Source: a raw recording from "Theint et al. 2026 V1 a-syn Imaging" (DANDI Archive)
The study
The authors inject alpha-synuclein pre-formed fibrils, which seed aggregates, or a control solution into primary visual cortex (V1) of Thy1-jRGECO1a mice. They image the awake animals through a cranial window over the following months to ask how cortical alpha-synuclein pathology affects spontaneous and visually evoked activity.

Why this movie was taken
It is one of many recordings, across mice, depths and months, collected to measure activity; it was not chosen for its content and may be uneventful. Mouse 123 is awake and head-fixed before a black screen, 8 months after injection, with no visual stimulus. The file does not say whether it received fibrils or control. Two-photon imaging, 40 µm deep in V1. Left: jRGECO1a fluorescence, which brightens when neurons and their processes fire; it does not report aggregates. Right: the same field as dF/F against each pixel's 30th percentile in this clip, black 0% to white +60%, smoothed; faint flickering grain is photon noise. The clip is 59.6 s of a longer recording (10 Hz, four raw frames averaged, so 0.4 s per frame). Pixels are 1.1 µm. Frames are aligned sideways; motion in depth and bleaching are uncorrected.

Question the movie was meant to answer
What spontaneous calcium activity, if any, occurs in this field, where and when?

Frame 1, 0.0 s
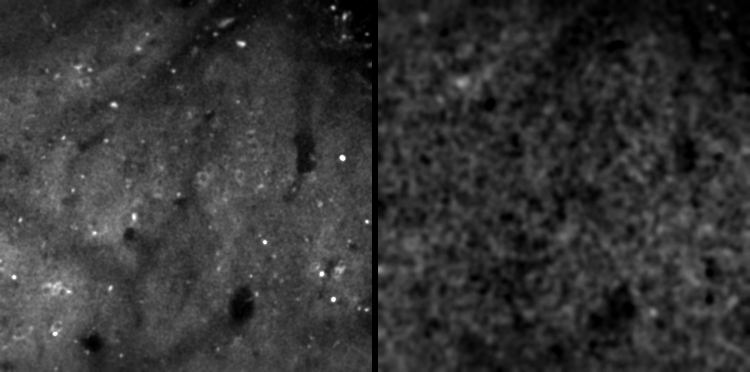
The tissue is superficial visual cortex, at a depth where layer 1 neuropil normally dominates: apical tufts of deeper pyramidal neurons interwoven with incoming axons. Thy1 drives jRGECO1a mainly in excitatory neurons. Their spikes and synaptic input let calcium in, the indicator brightens, and the signal decays over roughly a second as calcium is cleared. In an awake mouse without a stimulus, internally generated and arousal-related input can still drive single processes or the whole neuropil together. The recording asks which of these occurs here; the wider study asks whether alpha-synuclein pathology alters it, but this animal's treatment is unknown.

Fine processes blend into a diffuse fluorescent mat, interrupted by unlabelled gaps that are probably blood vessels. A few faint rings could be small somata with indicator-free nuclei. The compact bright puncta are probably lysosomal indicator deposits or lipofuscin; some coincide with low dF/F, so brightness here does not mean firing, nor does it identify aggregates.

At this moment the neuropil sits slightly above its low reference level, without a clear population event. One small patch, over a ring-like structure with puncta at the upper left, is modestly elevated and may be a weakly active cell; a single frame cannot separate that from noise or movement.

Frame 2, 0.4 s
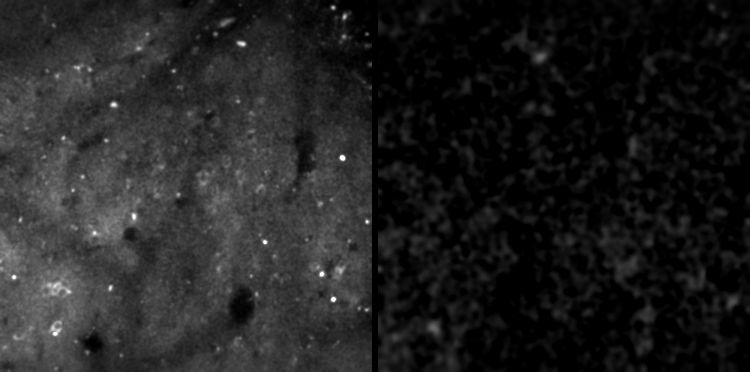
The superficial neuropil loses its shared rise within 0.4 s: mean fluorescence falls about 9%, leaving most tissue at or just below reference. Ebbing synaptic and axonal calcium fits best. jRGECO1a has a half-decay near 0.4 s in V1 neurons after a stimulus ends (PMC4846379), so it can follow a fall this fast. A depth shift large enough to dim the whole mat should also change the small inert puncta, and unstable excitation should scale them, yet together they stay within about 2%.

The upper-left ring drops further than the mat around it, from about 35% above reference to baseline. That supports the earlier idea of a weakly active cell there. The ring beside a bright punctum at the lower left does the opposite and rises modestly as the mat falls. Its ring also looks sharper, but cytoplasm that gains calcium outlines its nucleus more clearly, so this is not independent evidence of movement. It is a candidate for a weak transient, and no strong event occurs in this frame.

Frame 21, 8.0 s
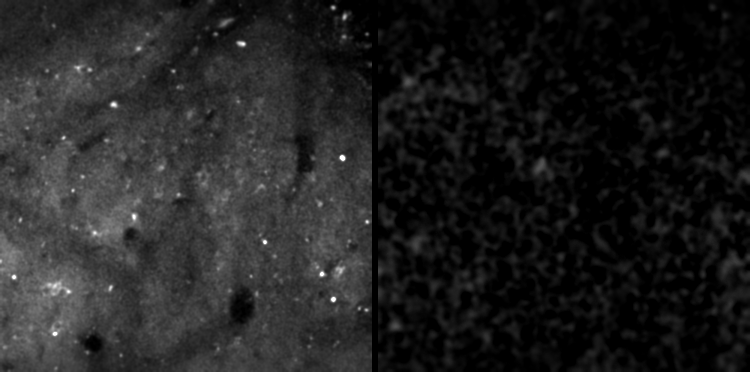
Two superficial neurons fire clearly, one after the other, without recruiting each other. A central ring, probably a small soma with an indicator-free nucleus, rises at 2.8 s, peaks near 65% dF/F at 3.2 s while most tissue is below reference, and decays stepwise through 4.0 s. A ring just below the upper-left puncta then jumps to about 100% by 4.4 s, holds there until 5.2 s, and is down to 30% at 5.6 s and near baseline by 6.0 s. Thin processes leading away from it brighten at 4.4 s, as dendrites of the same cell would. A second-long plateau with a fast fall fits sustained spiking followed by calcium clearance.

The upper-left neuropil rises with this neuron, to about 16% at 4.4 s, while central tissue is raised only 3%. Such a regional difference favours local input to that territory over movement of the whole plane.

Smaller elements brighten near the vessel-like gap at 6.4-6.8 s and in the upper centre. The whole mat rises together to about 10% at 7.2 s and has ebbed by 8.0 s.

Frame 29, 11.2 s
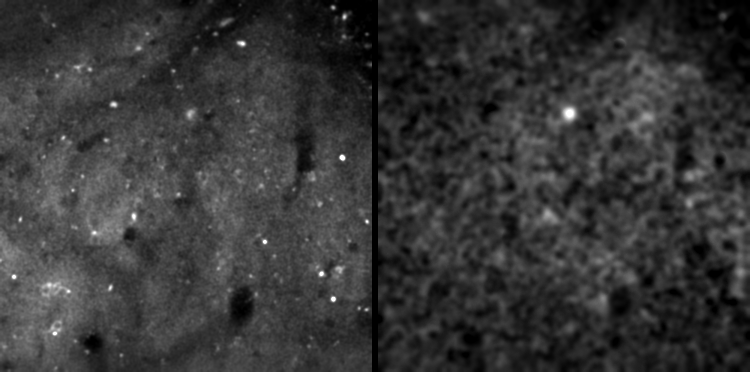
One superficial neuron, or a thick dendrite cut across, produces a second-long calcium transient. Its compact, filled profile in the upper central field climbs from about 18% dF/F at 9.6 s to 42% at 10.0 s and just over 70% by 10.4 s, then holds there through 11.2 s. It starts rising while surrounding neuropil is below reference, so a shared rise in level cannot explain it. Repeated spiking would plausibly stack calcium influx faster than clearance. A separate profile at the lower end of the vessel-like gap peaks near 36% at 10.0 s and fades by 10.8 s, suggesting briefer activity.

The neuropil then brightens together, modestly at 10.8 s and to about 12% by 11.2 s, consistent with shared synaptic or axonal input. Inert puncta do not rise with it, which argues against unstable excitation. The tissue moves sideways by about 0.3 µm at 10.8-11.2 s, as a small body movement might cause, so a slight focus change cannot be excluded. The transient in the compact profile began before that shift.

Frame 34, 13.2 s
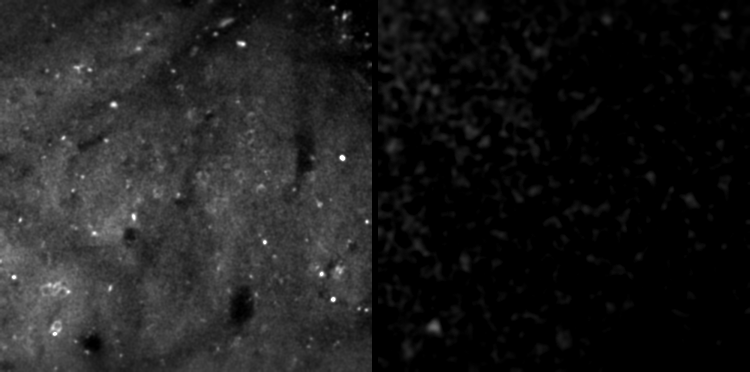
The lower-left ring produces a clean calcium transient. It reaches about 90% dF/F within one frame at 11.6 s and decays stepwise to 57% at 12.0 s, about 45% at 12.4-12.8 s and 25% at 13.2 s. A fast rise, a process brightening beside the soma, and clearance lasting more than a second are what a spike burst in a small neuron would produce, and the decay outlasts the fall of the surrounding neuropil.

The upper-central profile clears calcium over the same period, from about 70% at 11.2 s to 41% at 11.6 s and 16% at 12.0 s. That halving in about 0.4 s matches jRGECO1a's decay in V1 neurons (PMC4846379), so no movement out of the plane is needed. A profile below the vessel-like gap peaks at 11.6 s and a ring above the lower-right puncta at 12.4 s, so firing remains sparse and mostly out of step.

The neuropil peaks near 13% at 11.6 s, weakens, recovers to 10% at 12.8 s and is below reference by 13.2 s. The last fall is faster than the usual decay, but inert puncta do not change with it, so depth movement is not a good explanation either.

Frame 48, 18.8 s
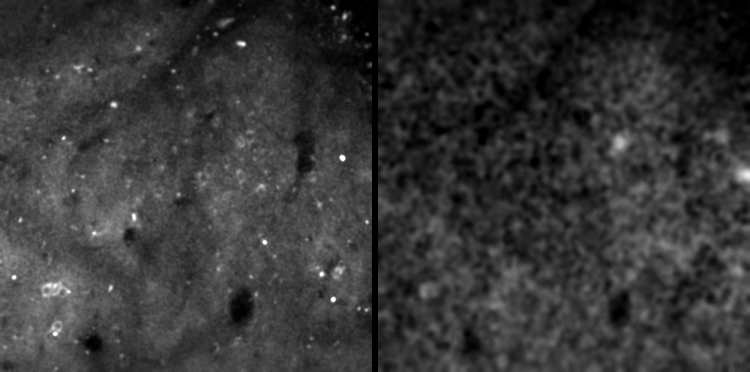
Several superficial neurons fire almost together at 18.4 s, just before the neuropil reaches a shared peak. The lower of two neighbouring ring-like cells in the upper centre reaches about 55% dF/F, a ring in the cluster above the lower-left ring about 53%, and a profile at the field's edge about 40%, while the upper-left neuropil stays at reference. By 18.8 s the mat is raised about 12% overall, most to the lower right. Shared axonal and dendritic input, perhaps arousal-linked, would explain cells and mat rising within one frame of each other.

The two neighbouring cells otherwise follow different courses. The upper one is intermittently active from 14.0 to 16.8 s, up to about 45%. The lower has a small transient at 14.0 s and a larger one at 18.0-18.4 s, when both are active. The fixed structures around them look as usual at these moments, so independent firing is a better reading than tissue moving through focus.

A profile at the lower end of the vessel-like gap builds over 16.4-16.8 s and fades, a likely brief transient. The edge profile stays bright for two frames and is probably an active element too.

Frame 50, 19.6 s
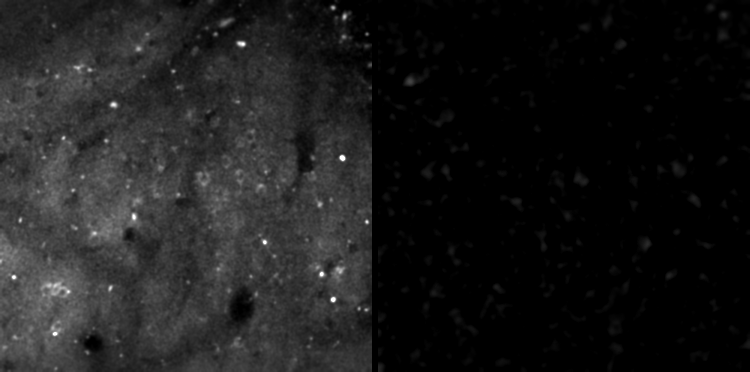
The superficial neuropil loses its shared rise in two steps, from about 12% to 9% at 19.2 s and then below reference almost everywhere by 19.6 s. Ebbing synaptic and axonal input explains the first step well. The second outpaces jRGECO1a's usual decay, so something further may contribute. It is probably not depth movement, because the inert puncta stay nearly constant. The central rings and lower-left ring look fainter because their own indicator signal has fallen along with the mat.

One small cell or process left of the upper-left puncta fires briefly. It is already slightly raised at 18.8 s, peaks near 62% dF/F at 19.2 s while the neuropil is ebbing, and is down to about 17% at 19.6 s as its surroundings collapse. Its time course is local, which a field-wide change cannot give.

The edge profile falls from 46% to 19% and then to baseline over 0.8 s. Halving in each frame is what calcium clearance from a brief burst would look like at this sampling.

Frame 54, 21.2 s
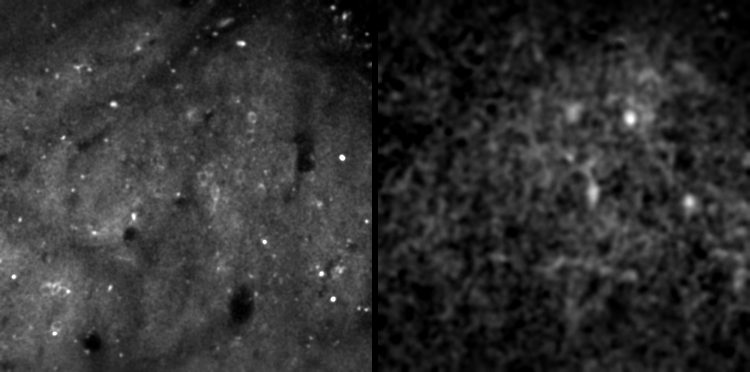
Several superficial neuronal elements brighten almost together at 21.2 s, mostly through calcium entry. An elongated central profile reaches about 49% dF/F along with a thin, curved process leading up from it, and faint streaks run across the tissue below. That shape suggests a dendrite, or a small cell with its process, lying partly in the plane. Two compact profiles, one over an upper ring and one below the vessel-like gap, also jump to about 50% within one frame. The profile left of that upper ring reached 39% at 20.8 s, while the neuropil was low, and stays near 36%, so it joins the activity one frame earlier.

The tissue shifts sideways by 0.3-0.4 µm from 20.8 s, slightly more than before 11.6 s. A small body movement could both shift the brain and accompany arousal-related input. Some change of focus is possible here, so the individual jumps deserve more caution than those in steady frames.

The neuropil is raised about 8% at 20.4 s, falls to about 1% at 20.8 s and returns to 9%, strongest around the upper-right elements. Halving in 0.4 s is within reach of calcium clearance, so two pulses of shared input can explain it.

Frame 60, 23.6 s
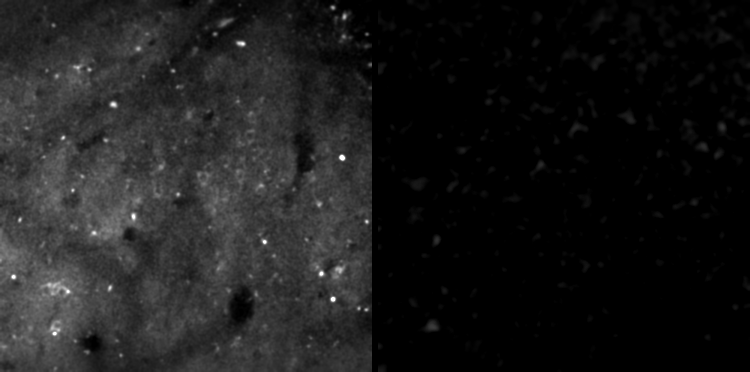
Scattered superficial neurons fire on and after a shared neuropil peak, which reaches about 14% at 22.0 s and drains away by 23.6 s. The elongated central profile peaks near 67% dF/F at 21.6 s and decays through 38% and 22% to baseline by 22.8 s, the course expected of calcium clearance. The profile below the vessel-like gap holds 50-60% from 21.2 to 22.4 s, consistent with repeated spiking, then drops to 14% within one frame. That drop is faster than the usual decay, so a small focus change may contribute. The tissue is still displaced by 0.2-0.4 µm and easing back.

Other elements join at different times: a small central profile at 22.0 s, the upper ring again at 22.4 s, and a profile farther up, which climbs to about 70% at 22.8 s while the mat is falling. The lower-left ring rises to about 40% at 22.0-22.4 s, dips, and rises again to 34% at 23.2 s, fair evidence of two weak bouts.

The neuropil weakens gradually from 12% at 22.4 s to 4% at 23.2 s, as waning input would, before a sharper final drop. Inert puncta do not fall with it.

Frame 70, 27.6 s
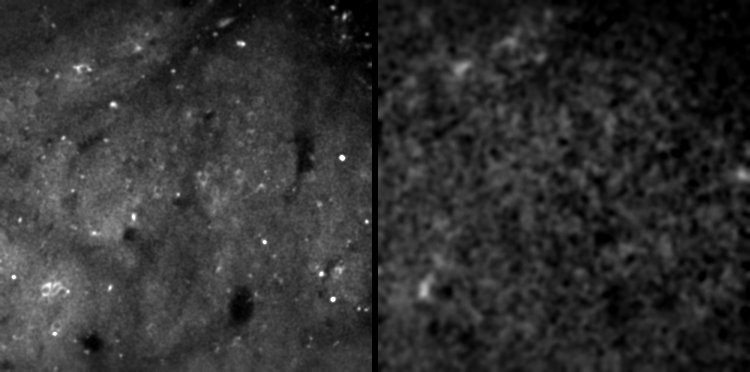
A thin process beside the lower-centre vessel gap, probably an apical-tuft dendrite running partly within the plane, brightens twice. At 24.8 s it appears as a segmented streak averaging about 15% dF/F, is weak at 25.2-26.0 s, returns more strongly at 26.4 s, with its brightest part above 40%, and leaves only a trace by 26.8 s. Both rises occur while most neuropil is low, so two bouts of calcium entry in one dendrite are likely. The tissue slips sideways by about 0.4 µm at 26.8 s, so movement may help remove it then.

A central ring in line with this process brightens at 24.4 s against very dark neuropil and persists at 24.8 s, when the streak appears. A compact profile farther up rises with the streak at 26.4 s. These may be parts of one cell or neighbours driven together.

By 27.6 s the neuropil is raised about 10%. The upper-left punctate profile and a ring in the cluster above the lower-left ring brighten to about 36% and 44%, the latter starting at 27.2 s. The lower-left ring stays at baseline throughout, so it is simply silent while its neighbours fire.

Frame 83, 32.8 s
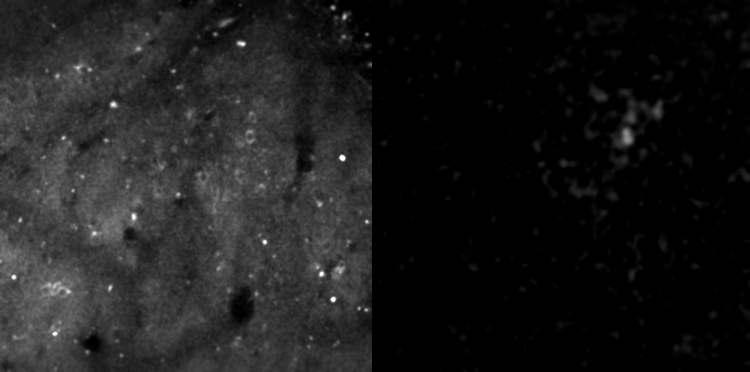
Superficial neuropil reaches its strongest shared rise so far, about 16% at 29.6 s, and several neurons fire with it. The lower-left ring and a ring in the cluster above it reach about 65% dF/F at 29.6-30.0 s and fall to about 15% by 30.4 s. An upper-central ring peaks near 62% at 29.6 s after a rise at 29.2 s, and the upper-left punctate cell reaches 51% at 29.2 s. Cells and mat rising together suggest shared drive, whereas two central rings had already brightened in quiet neuropil at 28.8 s.

A second shared rise, about 13%, follows at 31.2 s. The edge profile brightens at 28.0, 29.2-30.0 and 31.2-31.6 s, returning to baseline between the first two. Its repeated, graded rises at one site make it a probable active element.

A second upper ring farther right fires twice, about 55% at 31.6 s and 64% at 32.4 s, each time falling by more than half in the next frame. It remains the brightest spot at 32.8 s, when nearly all other tissue is below reference. That persistence against a falling mat fits a spike burst and needs no change of plane.

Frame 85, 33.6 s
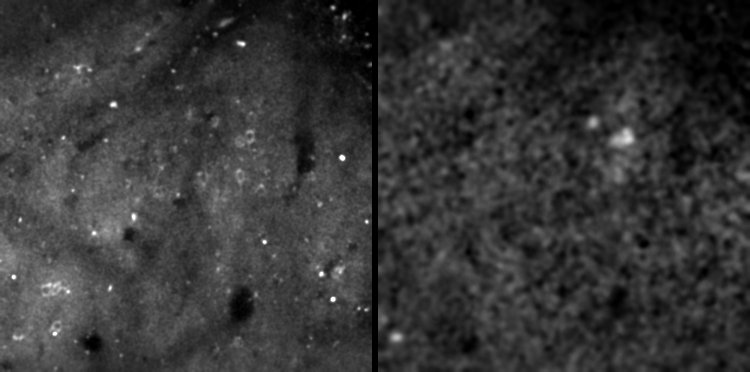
The superficial neuropil recovers from its collapse over 0.8 s, first mainly at the upper left, then across the field to about 12% above reference. Returning shared input is the likely cause. The uneven start suggests that the upper-left territory receives it first.

The right-hand ring carries on firing. Its dF/F is about 31% at 33.2 s and 49% at 33.6 s, a third rise after those at 31.6 and 32.4 s, and the ring touching its left side jumps to about 46% at 33.2 s. Both are neurons with their own time courses: the left one leads here, while the right one had already been active alone. The structures around the pair look as usual, so movement into view is unlikely.

The elongated central profile brightens only at 33.2 s and is largely lost by 33.6 s, a brief transient. By then another upper-central ring has reached about 42% and a small profile left of the lower-left ring about 46%. These brief events in separate cells fit sparse firing on top of the returning shared input.

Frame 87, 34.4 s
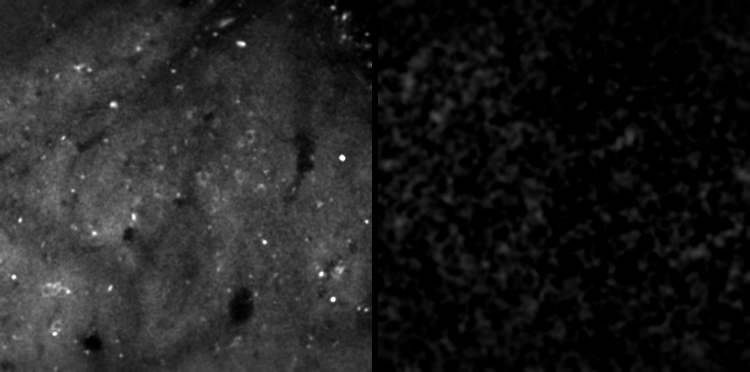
Superficial neuropil loses its shared elevation in two steps, to about 6% by 34.0 s and to reference by 34.4 s, least so toward the left. Ebbing axonal and dendritic input, followed by calcium clearance, explains both steps. The loss roughly halves and then nearly completes, and the central anatomy matches its usual pattern at the end.

The touching pair of rings clears calcium at the same time. The right-hand cell falls from about 49% to 36% and then 16% dF/F, the left from 40% to 24% and 13%. This stepwise decay follows sustained spiking, and the rings look fainter because their own signal is falling. A neighbouring ring just below stays visible at 34.0 s but is barely raised, so the pair's activity is local to those two cells.

The other upper-central ring is back near baseline by 34.0 s. The profile left of the lower-left ring is still at about 23% then and reaches baseline at 34.4 s. Both courses fit brief transients ending within one or two frames.

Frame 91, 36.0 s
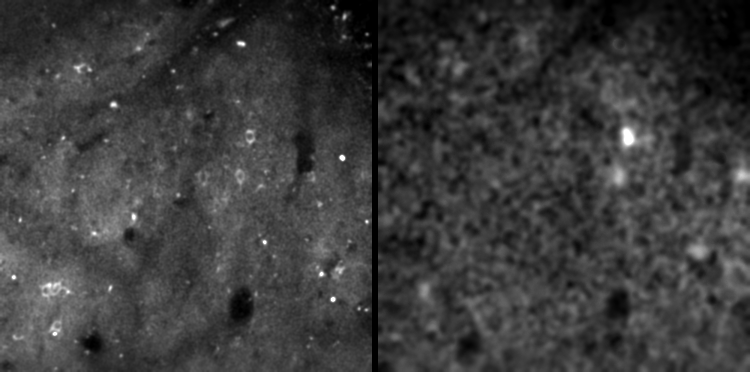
Superficial neuropil brightens together to about 14% by 36.0 s, after a partial recovery at 34.8 s and another low through 35.2-35.6 s. Shared axonal and dendritic input is the likely driver, because the inert puncta do not change with it.

The touching pair of rings shows its members separately. The left cell reaches about 37% dF/F at 34.8 s and lingers near 20% as the mat collapses. The right cell is near baseline at 35.2-35.6 s, then jumps to about 76% within one frame at 36.0 s. The central ring below it rises to about 44% in that frame, though much of this is the shared rise. The pair's surroundings look as usual, so a spike burst in the right-hand cell explains the jump without movement, and three adjacent cells with different histories argue against a single shift of plane.

The edge profile reaches about 55% at 34.8 s, falls to 22% and 16%, and rises again to 49% at 36.0 s. That decay is what calcium clearance would give, and the second rise coincides with the neuropil, so it is probably an active element sharing some of that input.

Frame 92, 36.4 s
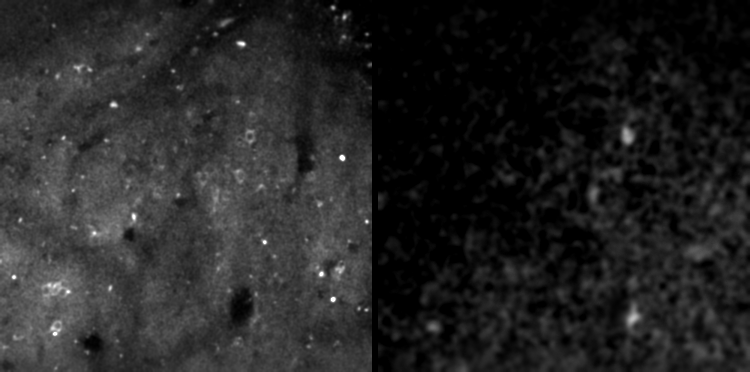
The right-hand cell of the touching pair starts clearing calcium after a brief spike burst. Its dF/F falls from about 76% to 34% in 0.4 s while its ring remains visible. Halving in that time is close to jRGECO1a's decay in V1 neurons (PMC4846379), even allowing that part of the drop is the fall of the mat around it.

Superficial neuropil falls below reference across the upper left but stays about 9% above it toward the lower right. Shared input is probably ebbing unevenly across territories. Inert puncta stay within about 1%, so tilting or depth movement is a poor explanation. The lower central ring loses its dF/F as its own small transient ends, and the elongated central profile and lower-left ring are modestly raised.

A compact profile on the far side of the lower-centre vessel gap reaches about 50% in this frame, up from 28% at 36.0 s, while the mat falls. It is probably a brief transient in a small cell or cut process. It lies tens of micrometres from the dendrite active at 24.8-26.4 s, so nothing links the two. The edge profile has lost its signal within one frame.

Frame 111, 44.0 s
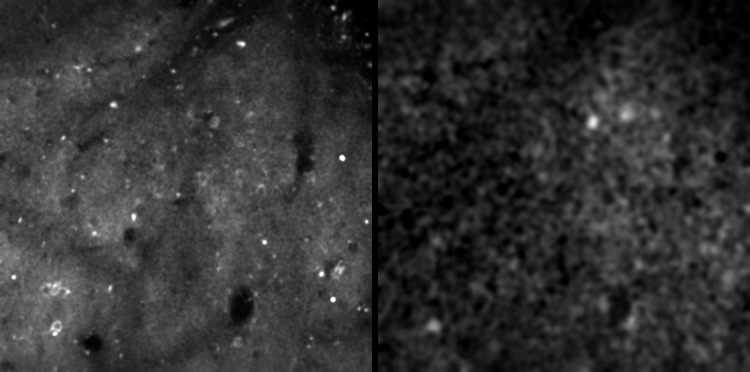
Superficial neuropil stays mostly quiet but is interrupted by short shared rises. It is at or below reference almost everywhere at 38.8 s, jumps to about 9% in all quarters of the field at 39.2 s and ebbs again by 40.0 s. A weaker rise follows at 42.4 s, and it returns to about 9% at 44.0 s, strongest toward the lower right. Brief pulses of shared axonal and dendritic input fit best, since the inert puncta do not follow these swings.

The upper-left punctate cell fires in two bouts. It reaches about 60% dF/F at 38.0 s, before the shared pulse and in quiet tissue, falls to 12% by 38.8 s, then returns to 54-63% at 39.2-39.6 s and is still at 40% at 40.0 s. A small ring beside the lower-right puncta reaches about 42% at 40.0 s and halves by 40.4 s with its surroundings unchanged. Both are convincing calcium transients.

At 44.0 s, a rounded upper-central profile jumps from baseline to about 60%. It becomes visible as it does so, which is what indicator-filled cytoplasm gaining calcium would look like.

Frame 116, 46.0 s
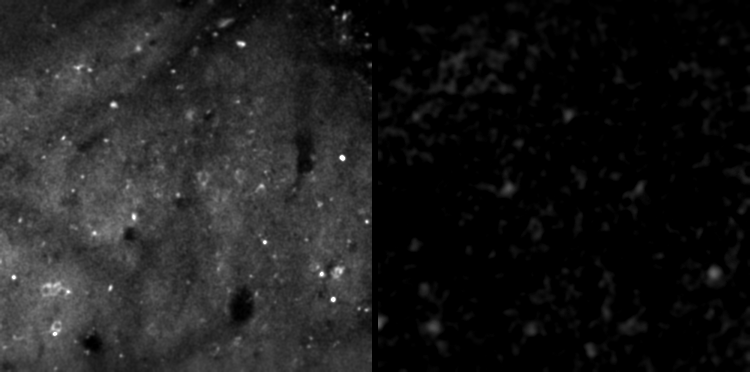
One upper-central cell or cut process clears calcium after a brief burst. The rounded profile that reached about 60% dF/F at 44.0 s fades through 45% and 39% to 23% at 45.2 s, and is at baseline by 45.6 s. Its decay continues while the neuropil around it rises again, which favours firing over any shared change in level.

Superficial neuropil follows a different course: it weakens by 44.8 s, rises to about 10% at 45.2 s, then falls below reference almost everywhere by 46.0 s, least so at the upper left. A short pulse of shared input explains this, with most of it gone in two frames. A neighbouring profile just to the left is modestly raised at 45.2-46.0 s, a weak and doubtful transient.

An element beside the lower-right puncta brightens to about 26% at 46.0 s against the collapsing mat. It lies about 12 µm from the ring that fired at 40.0 s, which stays at baseline now, so this is probably a second small cell or process and not a repeat. The edge profile peaks near 38% at 45.2 s with the neuropil and is largely gone by 46.0 s.

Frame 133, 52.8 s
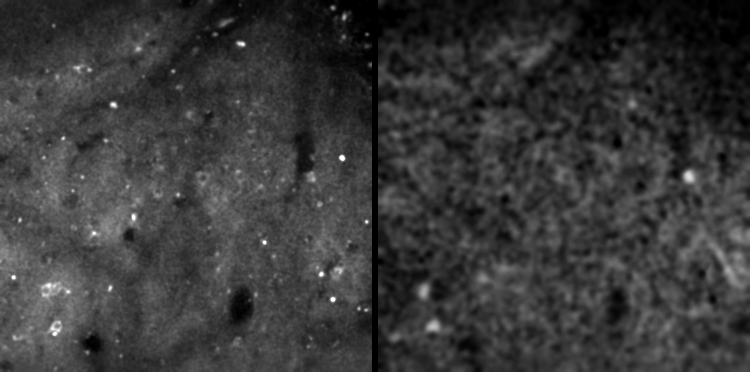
Superficial neurons fire in small groups while the neuropil stays mostly quiet, rising only to about 6% at 47.6-48.0 s. At 46.4 s the lower-left ring and the profile on the far side of the lower-centre vessel gap reach about 50% dF/F together, the latter for the second time. At 49.2 s a central ring reaches about 47%. The lower-left ring is then raised from 48.8 to 50.4 s, at 22-39%, falls to baseline, and rises again at 51.6 s. Stopping and restarting like this fits bouts of weak firing.

At 51.6 s several small elements fire at once with the mat only slightly raised: one beside the lower-right puncta (47%, the element active at 46.0 s), a ring just above it, a central profile, and the profile at the lower end of the vessel-like gap (31%). All have dropped to 20% or less by 52.0 s. Shared drive to a subset of cells is plausible.

At 52.8 s the neuropil rises to about 13%, almost everywhere. The profile at the lower end of the gap fires again, more strongly (55%), the two lower-left cells brighten, and a long process, probably a dendrite, stands out at the lower right. Shared axonal and dendritic input probably drives this.

